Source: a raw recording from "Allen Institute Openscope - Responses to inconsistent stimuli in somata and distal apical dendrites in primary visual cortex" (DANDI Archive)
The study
Mice were habituated to head-fixation on a running disc and to repeating, consistent visual sequences. Occasional inconsistent events were then introduced over three or more sessions, with two-photon calcium imaging of cell bodies or distal apical dendrites of layer 2/3 or layer 5 pyramidal neurons in primary visual cortex. The collection was made to ask how these compartments respond to pattern-violating stimuli and whether this changes with experience.

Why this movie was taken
It is one excerpt of many recordings, not chosen for its content: session 1 of 4 deposited for an awake male mouse (433448, Rbp4-Cre_KL100;Camk2a-tTA;Ai93, 106 days old). Layer 5 distal apical dendrites are imaged 20 µm deep; GCaMP6f brightens when calcium rises. Left: fluorescence. Right: dF/F against each pixel's median in this clip, 0% black to +110% white, dim pixels damped. Squares flow leftward at 50 degrees/s throughout; 25% reverse direction from 17.4 to 20.4 s. The mouse runs throughout (2 s means 15-22 cm/s); pupil diameter is 0.61-0.66 mm. There are 160 frames, about 0.3 s apart, over 47.47 s, each averaging 9 raw frames, so faster changes are blurred. Single plane, motion-corrected by the authors, smoothed; pixels 1.04 µm; possibly rotated or mirrored. No clock is printed.

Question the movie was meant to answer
Does dendritic calcium activity change during the inconsistent flow, and if so where and when, compared with consistent flow?

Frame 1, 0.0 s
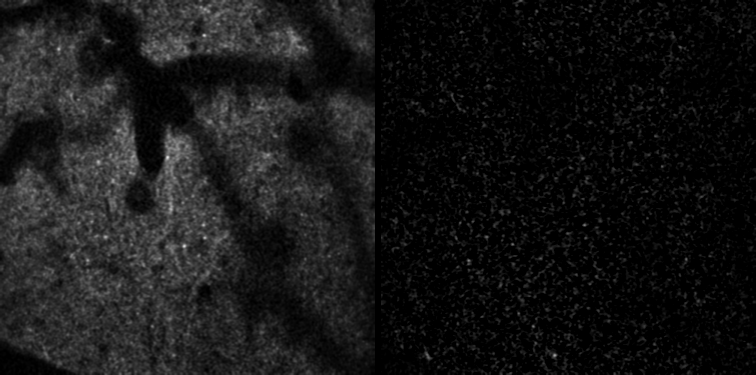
The apical tufts of layer 5 pyramidal neurons spread through layer 1 of visual cortex, 20 µm below the surface, and their GCaMP6f makes up the finely granular glow here: thin branches and probably spines, too densely packed to trace to individual cells. Blood vessels, which carry no indicator and absorb light, run through this neuropil as dark branching trunks and shadows.

Known from other work, tufts receive long-range feedback from higher cortical areas and thalamus, along with neuromodulatory and local inhibitory input. Feedforward drive is classically placed nearer the soma, though in secondary visual cortex axons from primary visual cortex also reach the lower tuft (PMC9034780). Calcium enters a tuft through NMDA receptors and voltage-gated channels, during local dendritic spikes or when somatic spikes propagate back, so a transient may light one segment or a whole branch. If the tuft compares predicted with actual motion, reversing a quarter of the squares should change its calcium; running and arousal can also change it, which makes the steady running useful.

Under consistent leftward flow, the tufts are now close to their resting calcium level. The dF/F map holds scattered, dim speckle, mostly photon noise, with no long branch clearly active; a few slightly brighter points near the lower edge could be small local events, but one frame cannot establish that.

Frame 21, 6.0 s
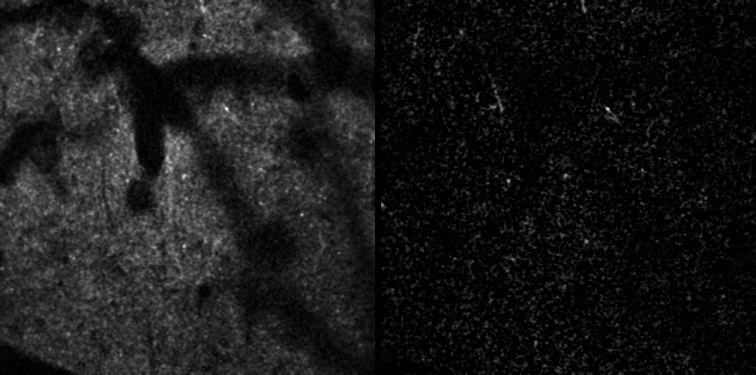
A few dendritic segments activate at a time while the rest of the tuft neuropil stays near rest, all under consistent flow. Several short pieces near the upper vessels light at 1.2 s, and between 5.1 and 5.7 s an oblique branch roughly 60 µm long, below the trunk, brightens and fades. At 6.0 s GCaMP6f brightens along a short branch just beside the main vessel trunk and along another on the far side of the fork, with a bright point at one end; a third segment lights at the top edge. Their thin, continuous shape is what separates them from photon noise.

Most of these signals appear and go within about a second, and adjacent segments do not join in. Local dendritic spikes or clustered synaptic input could do this. But labelling here is dense, so adjacent segments may belong to different cells, and a whole-tuft event in one neuron would look just as local where only a stretch of its arbor lies in the plane. In sparsely labelled layer 5 neurons of mouse visual cortex, only about 3% of tuft transients were confined to one branch (PMC6974354), which favours that second reading. Isolated points could be spines or noise. This sparse, shifting activity is the baseline that any response to the reversal must exceed.

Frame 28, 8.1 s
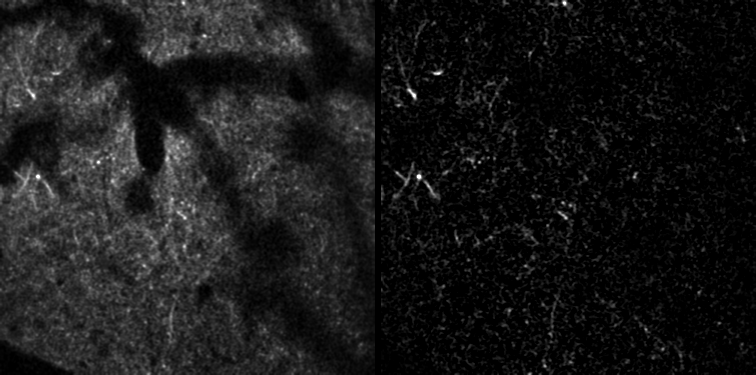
Whole forked stretches of tuft now activate, where earlier I saw mainly isolated segments. At 6.9 s a dendrite at the left edge brightens strongly along two limbs that appear to meet at its brightest stretch. It was faint at 6.6 s, still bright at 7.2 s, weaker by 7.5 s and largely gone by 7.8 s. A curved branch beside the small vessel above follows a similar time course, so it may belong to the same neuron. Shared timing across limbs favours a spike spreading through the arbor, started in the tuft or back-propagating from the soma, over input to a few spines.

By 8.1 s a different set is active: crossing segments and a bright point just below that vessel, perhaps a dendrite rising through the plane, plus short pieces above it and near the trunk's tip. Some of these were already faintly lit at 7.8 s.

The segment beyond the fork stays lit from 6.0 until about 7.2 s, longer than most of its neighbours. All this occurs under consistent flow, so strong branch events alone cannot signal a violation.

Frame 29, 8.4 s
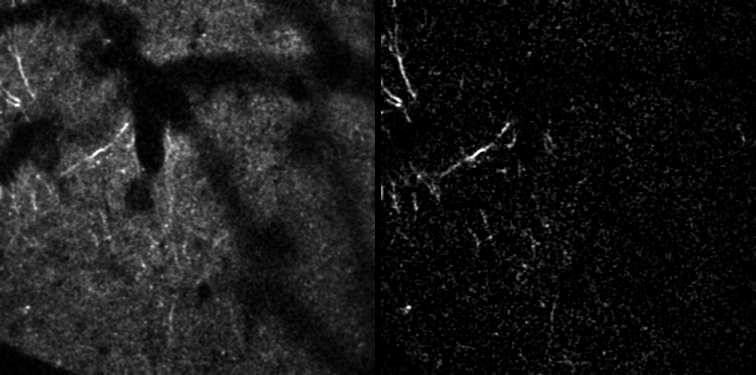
A long stretch of tuft activates almost at once under consistent flow. Between 8.1 and 8.4 s, GCaMP6f lights a dendrite beside the main trunk's tip, running roughly 100 µm toward the crossing segments seen earlier, with little or no signal along it one frame before. Calcium diffuses far too slowly to cover that distance in 0.3 s, so the branch probably depolarised as a unit, through a regenerative dendritic spike or a back-propagating one; the frames cannot show where it began.

Near the left edge, a branch bright mainly at one end now glows along its length, and two closely parallel segments join it. The crossing segments and their bright point fade. Such near-simultaneous switching could mean several cells firing in turn, but slight axial brain movement during running could also bring different parts of active dendrites into the plane.

Most tuft on the far side of the trunk stays near rest, so this activity remains local.

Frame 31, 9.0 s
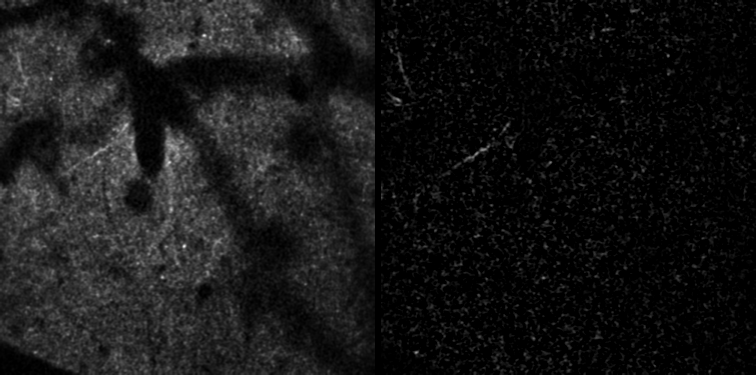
The active tufts fall back toward resting calcium almost together, still under consistent flow. The long dendrite beside the trunk and the branches near the left edge stay strongly lit through 8.7 s, then drop by 9.0 s to faint traces along the same paths, about a third or less of their dF/F one frame earlier. Fainter segments below the trunk had already dimmed by 8.7 s, while short branches near the left edge held or strengthened before fading.

Holding bright and then dropping suggests calcium entry continued for a few hundred milliseconds, probably through repeated spikes or a brief plateau, and then stopped. Thin dendrites buffer and pump calcium quickly, so GCaMP6f clearance probably sets the pace of the fall. The shared ending makes these branches look less like independent cells firing in turn: they may belong to one neuron, or to several losing a common drive or receiving shared inhibition. The vessel profiles keep their size through the fall, so a large axial shift is unlikely, though a slight one could still contribute.

The tuft thus returns to near-quiet without any stimulus change.

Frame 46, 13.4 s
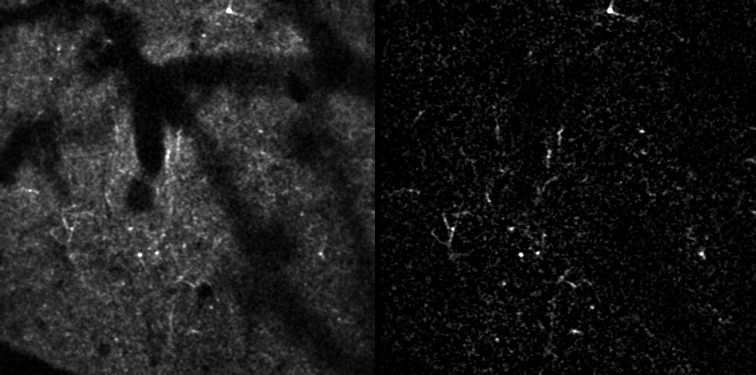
Many separate stretches of tuft are now active at once after about three seconds of near-quiet, about 4 s before the reversal. Between 9.3 and 12.5 s, calcium stays mostly near rest, apart from short segments beside the trunk and at the top edge and a bright spot beyond the fork, all around 10.4 s, then a faint beaded line there at 12.5 s. Recruitment is staged: a node on a dendrite at the top edge lights at 12.8 s, and a segment beside the trunk and a point below it follow at 13.1 s. By 13.4 s, GCaMP6f also lights beaded stretches along the trunk, a fork near the left vessel, short branches lower down and several bright points, probably dendrites crossing the plane or spines.

One layer 5 tuft can span several hundred micrometres, so a single neuron could account for some of this, but the scatter and the different onsets make activity in several neurons, perhaps with shared drive, plausible. The vessel outlines barely change, which argues against a large axial shift, though not a small one. Much of the neuropil stays dim. Such spontaneous clustering raises the bar: synchrony alone cannot identify a violation response.

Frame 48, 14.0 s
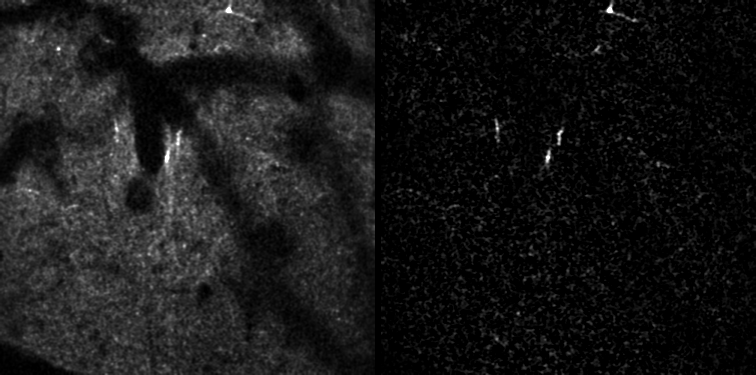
The cluster of active tufts now splits in two: most dendrites return to rest within 0.6 s, while a few keep their calcium high or raise it. The points on the far side of the trunk and several lower ones are gone or nearly gone by 13.7 s. The fork near the left vessel and the paired points below the trunk still glow then, but fade by 14.0 s. That is a plausible speed for GCaMP6f once calcium entry stops.

The segments flanking the trunk instead brighten by 13.7 s and stay lit, and the top-edge dendrite stays bright as its side branch becomes clearer. These were therefore not simply part of one shared event at 13.4 s; they probably belong to other neurons still spiking, or to branches receiving sustained local input. A small axial shift could still contribute, since fine dark profiles lower down look sharper, but it would not readily explain selective brightening. Flow remains consistent, so this divergence is not a reversal response.

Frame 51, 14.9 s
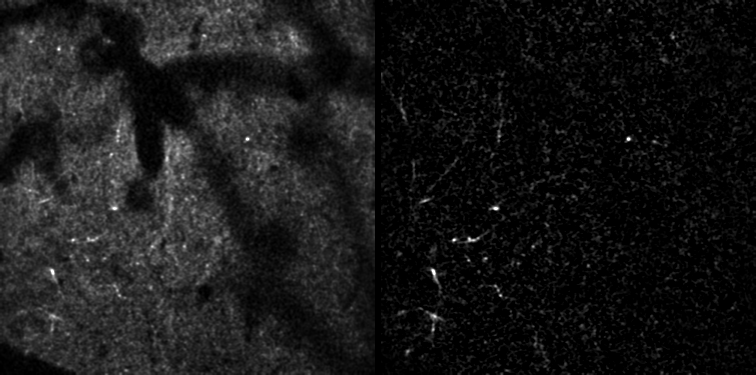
A new set of tufts activates within one frame, just after the previous set falls silent. The segments flanking the trunk and the top-edge dendrite dim sharply by 14.3 s and are nearly gone by 14.6 s, so their prolonged calcium entry also ended. By 14.9 s, GCaMP6f lights a beaded curved branch below the trunk, two branching dendrites lower down, fine faint lines near the left vessel and several isolated points. The branch on the near side of the trunk, dark at 14.3 s, faintly reappears over a longer stretch.

The faint lines and bright nodes could be thin and thick parts of one firing neuron's tuft, though several co-driven cells remain possible. A short beaded chain was already lit at 14.6 s, before the rest; it may reflect local input or a separate cell. Beyond the trunk, one bright point stands out and most neuropil stays quiet, which favours selective recruitment over a general arousal effect. The reversal is still 2.5 s away.

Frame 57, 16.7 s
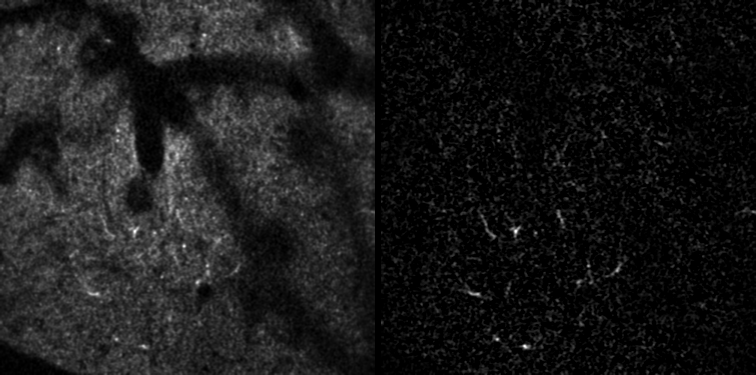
Tuft activity passes through a near-silent trough and then restarts in different dendrites, still 0.7 s before the reversal. The set lit at 14.9 s fades sharply by 15.2 s and is gone by 15.5 s, consistent with brief calcium entry followed by clearance. The point beyond the trunk lasts longer, still dimly lit at 15.5 s, and so probably belongs to a separate process. A short segment near it activates at 15.5 s and stays lit through 15.8 s; by 16.1 s almost the whole field is at rest.

After a short branch lights near the upper vessels at 16.4 s, GCaMP6f brightens at 16.7 s in several short curved stretches and a three-pronged spot below the trunk, probably a branch point. One point near the lower edge was already active at 16.4 s. The paths mostly differ from those at 14.9 s, suggesting that other neurons or branches have been recruited, though a small axial shift could contribute. Because the flow is still consistent, activity that continues past 17.4 s need not be caused by the reversal.

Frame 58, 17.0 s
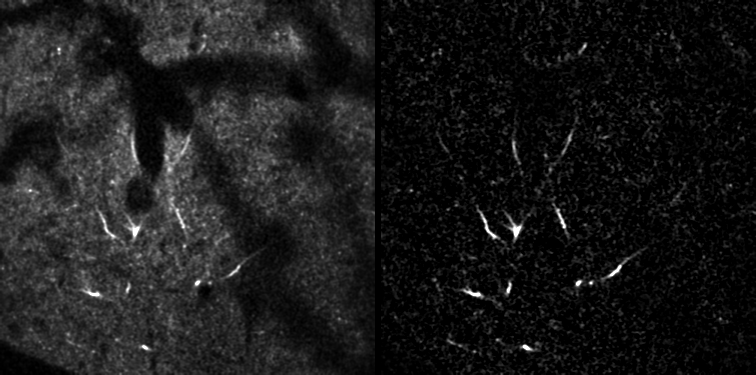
The dendrites that began to activate at 16.7 s now reach the strongest shared calcium rise so far, about 0.4 s before the reversal. The three-pronged spot below the trunk becomes a bright node with several thin processes fanning out, which supports its being a branch point. The curved segments on either side of it and lower down brighten along the paths they followed one frame earlier, so the same dendrites are still admitting calcium. Stretches flanking the trunk and a short branch near the upper vessels join in.

These pieces are spread around the node, so they could be parts of one neuron's tuft, intermittently in the plane, during a burst or dendritic plateau; several co-driven cells would look similar. The vessel fork and the dark profile below it keep their outlines, apart from the bright dendrites now edging them, so a large axial shift is not what exposes these branches. The unresolved neuropil between them has also brightened slightly, by about 3%, since 16.7 s. Because the flow is still consistent, this surge cannot be a violation response, and its decay will overlap the reversal's onset.

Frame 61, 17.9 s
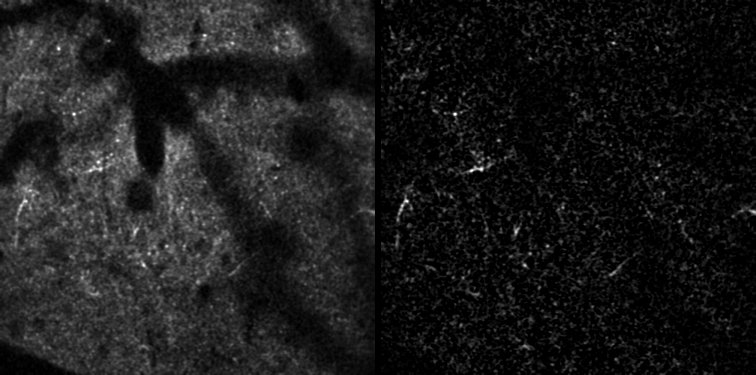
The strongly active tufts reach their calcium peak near 17.3 s, stay loaded across the reversal at 17.4 s, then fall silent almost together between 17.6 and 17.9 s. At 17.3 s, fine processes extend from the branches flanking the trunk toward the node and the neighbouring segment, so these pieces look more like one neuron's tuft, with the node perhaps where an ascending dendrite divides. The trunk branches dim first, by 17.6 s; by 17.9 s only traces remain at the node and in the branch beyond it.

The reversal could have recruited inhibition, but the burst near 8.7 s ended equally steeply without it, falling to about a third within one frame. The vessel outlines hold, so an axial shift need not be invoked.

By 17.9 s, a short branch near the left vessel and a curved one at the left edge, both silent until now, light up, about 0.5 s after the reversal. They are candidate reversal responses, but no stronger than earlier spontaneous switching. A segment at the opposite edge brightens too, but it had already glowed at 13.4 and 16.7 s. The diffuse neuropil stands about 6 to 7% above its usual level from 17.3 s, its highest so far; that rise began at 16.7 s, so at least its start is not caused by the reversal.

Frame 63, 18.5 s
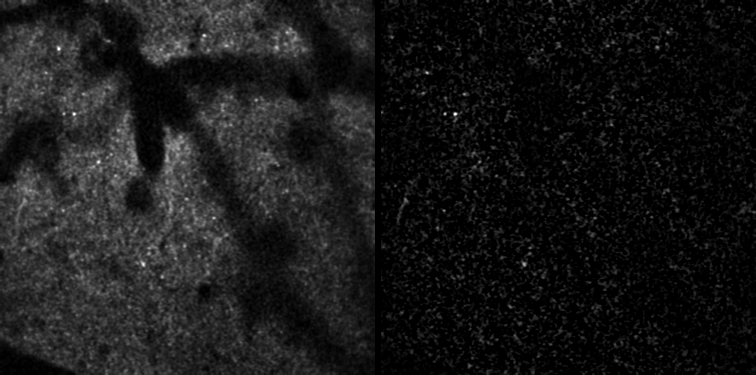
The tufts slide into near-silence about 1.1 s into the reversal, while a quarter of the squares still move the wrong way, after a short phase of activity on the left of the field. Of the candidate responses at 17.9 s, the curved dendrite at the left edge strengthens: by 18.2 s GCaMP6f is brighter and more continuous along it, so calcium probably kept entering through further spikes or a brief plateau. By 18.5 s it has fallen to a faint trace. The branch near the left vessel breaks into a cluster of points at 18.2 s, a little dimmer overall, and then almost disappears, while the segment at the opposite edge and the short pieces below the trunk fade.

A pair of points near the upper left vessel outlasts these branches; the same pair lit at 0.6 s, so they may be spines or dendrites crossing the plane with their own spontaneous input.

The diffuse neuropil stays about 7% above its usual level, in every part of the field, until 18.2 s and falls to about 3% by 18.5 s. This could be summed weak activity in many unresolved branches, prolonged by the reversal, but it began before it, and a small brightness or focus change would look alike. So the violation is followed by two newly active branches and a possible faint, field-wide rise, but by no strong or sustained dendritic cluster in this plane.

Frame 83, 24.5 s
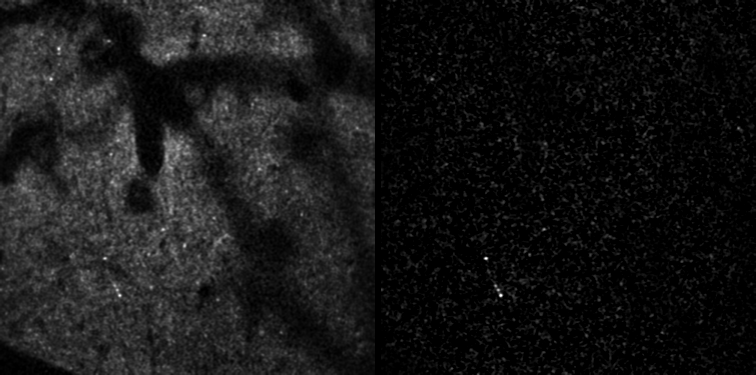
The tufts stay mostly near resting calcium through the rest of the reversal and the return to consistent flow at 20.4 s, but not entirely. At 18.8 and 19.1 s GCaMP6f lights a long, thin process between the left vessel and the trunk, roughly 100 µm in all, and at 20.3 s a bright point beside the trunk's tip with a short stretch of dendrite. The process appears to follow a path faintly lit at 14.9 s, before any reversal, so it is a weak candidate for a violation response. The diffuse neuropil rises again modestly near 19.1 to 19.4 s and is back at its usual level by 20.6 s. No surge follows the restored flow: only points and short fragments light, the clearest at 22.7 s and, as a segment with two bright points, at 23.3 s.

The violation may have suppressed the tufts, but the first six seconds and the lull from 9.3 to 12.5 s were about as quiet without it, so weak shared drive is an equally good explanation.

From 24.2 s, brightest at 24.5 s, a row of beads lights below and left of the trunk, spanning roughly 45 µm. The same beads lit at 0.6, 14.6 and 22.7 s. Their alignment and repeated joint activity suggest one thin process, either a dendrite with swellings or spines or a layer 5 axon collateral with boutons, active spontaneously.

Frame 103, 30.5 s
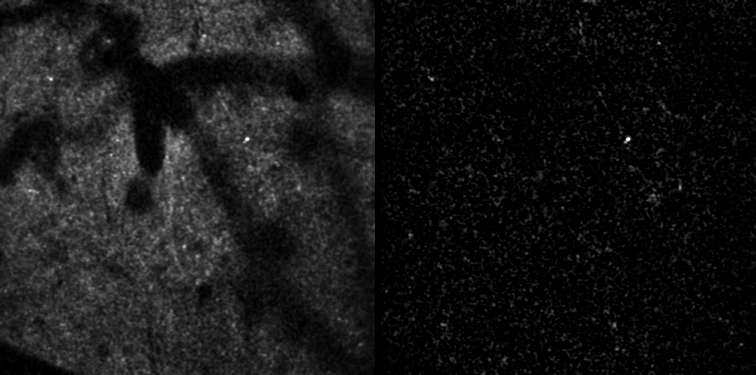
The tufts stay mostly near resting calcium for another six seconds of consistent flow, with only small, scattered events. The beaded row dims along its length by 25.4 s and relights weakly, again as a unit, at 25.7 and 26.0 s, as expected if its beads belong to one process. Beyond the trunk, a short curved segment with a point beside it lights modestly up to 26.6 s, and a faint thin line appears at 27.5 s.

The clearest event comes at 29.0 to 29.6 s, when the top-edge node with its side branch lights together with the segments on one side of the trunk. These are the sites that were active together from 12.8 to 14.3 s, now weaker, so one neuron, or a stable co-driven set, has probably fired again. At 30.5 s a compact pair of touching points is brightest beyond the fork, at the spot that lit at 10.4 and 14.9 s. It could be a spine with its parent branch, a bouton or a dendrite crossing the plane.

This quiet has now outlasted both the earlier lull and the reversal, persisting 10 s after normal flow returned. That weakens suppression tied to the violation itself; a lingering after-effect, adaptation or slow change in cortical state remains possible. Running continues, so locomotion alone does not keep these tufts active.

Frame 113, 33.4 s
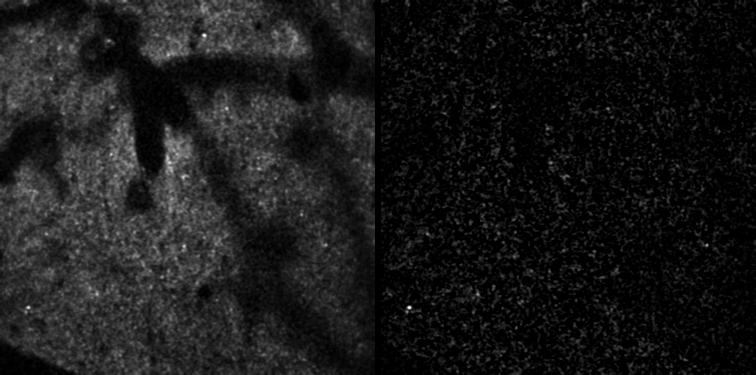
A few dendrites activate in turn while most of the tuft stays near resting calcium, more than 10 s after consistent flow returned. By 31.0 s, GCaMP6f brightens along two separate branches at the top edge, one beside the upper vessel and one farther left with a bright point along it, perhaps a spine or swelling. Both are still lit at 31.3 s, though the one by the vessel is weaker, and both are gone by 31.9 s. Their shared timing suggests one neuron whose tuft lies mostly outside the field, or two co-driven cells.

Other sites then take over: a faint beaded line beyond the fork and a short segment below and left of the trunk at 31.9 s, then a curved branch at the far top corner at 32.5 s, which fades by 33.4 s. The pair from 30.5 s had largely faded by 31.0 s and relights weakly at 31.6 and 31.9 s, so its calcium entry comes in brief, repeated episodes.

At 33.4 s one compact point remains near the lower left edge, probably a spine, bouton or crossing dendrite. Spontaneous branch events are therefore returning, but not the broad clusters seen before the reversal.

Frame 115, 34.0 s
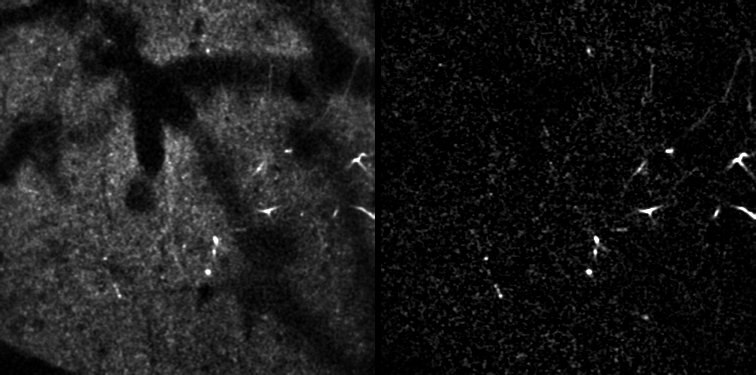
The broad, clustered tuft activation now returns, 13 s after consistent flow resumed, and mainly in dendrites beyond the trunk that have been mostly quiet. From near-silence at 33.4 s, GCaMP6f lights a three-pronged branch point, a fork and a curved segment at the far edge, and a column of three bright points by 33.7 s. All are still strong or brighter at 34.0 s, when long, faint processes also appear toward the upper vessels.

This joint onset across roughly 200 µm suggests one neuron's tuft, crossing the plane in pieces and invaded by a burst or dendritic plateau; co-driven neighbours could look similar. The fine processes may emerge as their calcium climbs, though the changed profile near the upper left vessel allows a small axial shift. A short beaded row left of these points also lights, perhaps from a separate cell.

With no stimulus change, this event shows that strong clusters recur spontaneously, and makes the long quiet weaker evidence for a lasting effect of the violation.

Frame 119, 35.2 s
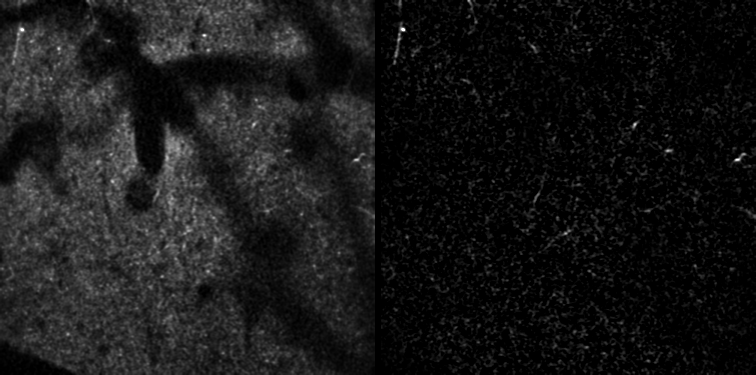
The tuft cluster beyond the trunk holds its calcium high for about a second and then falls nearly silent together, still under consistent flow. GCaMP6f stays bright in the fork, the three-pronged branch point and the column of points through 34.6 s. The column and the branch point weaken by 34.9 s, and by 35.2 s only traces remain at the fork and the curved segment. This sustained level followed by a joint fall fits a burst or dendritic plateau in one neuron, with clearance after calcium entry stops, though so steep a last step may include a small axial shift. The beaded row to the left had almost gone by 34.6 s, supporting a separate source.

As the cluster wanes, two top-edge branches light by 34.9 s, one beside the upper vessel and one farther left with a bright point; the latter, faint at 34.6 s, outlasts the other. They resemble the pair from 31.0 s, so one neuron, or a stable co-driven pair, has probably fired again.

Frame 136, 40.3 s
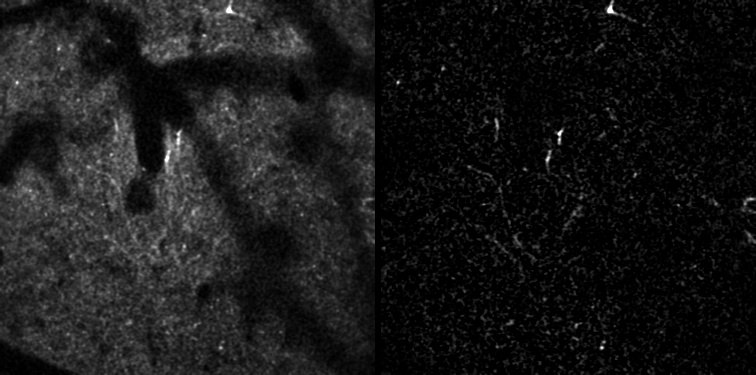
The tufts pass through several brief activations, then recruit two broader sets in quick succession, 18 to 20 s after consistent flow returned. From 35.8 to 36.7 s GCaMP6f lights scattered points and short segments, and a process running to the lower edge that was also lit at 8.1 s; nearly all are gone by 37.0 s. A short process near the left vessel is lit around 37.6 s, and by 38.5 s the field is at rest.

At 38.8 s, within one frame, a forked dendrite at the top edge lights strongly together with several pieces by the far upper vessel, more than 100 µm apart. They peak at 39.1 s, when a segment farther down beyond the trunk joins, and have nearly gone by 39.7 s. This looks like one neuron's tuft cut by the plane, or co-driven neighbours.

A different set then takes over: a top-edge node with a thin process and segments flanking the trunk rise from 39.7 s and are bright at 40.3 s, with curved pieces at the far edge and long, faint lines below the trunk. The lines could be thin tuft branches of the same firing neuron, or layer 5 axon collaterals. The node and trunk segments are the ones active together from 12.8 to 14.3 s and weakly near 29.3 s, so a fixed ensemble, perhaps one neuron, recurs spontaneously, further weakening any lasting effect of the violation.

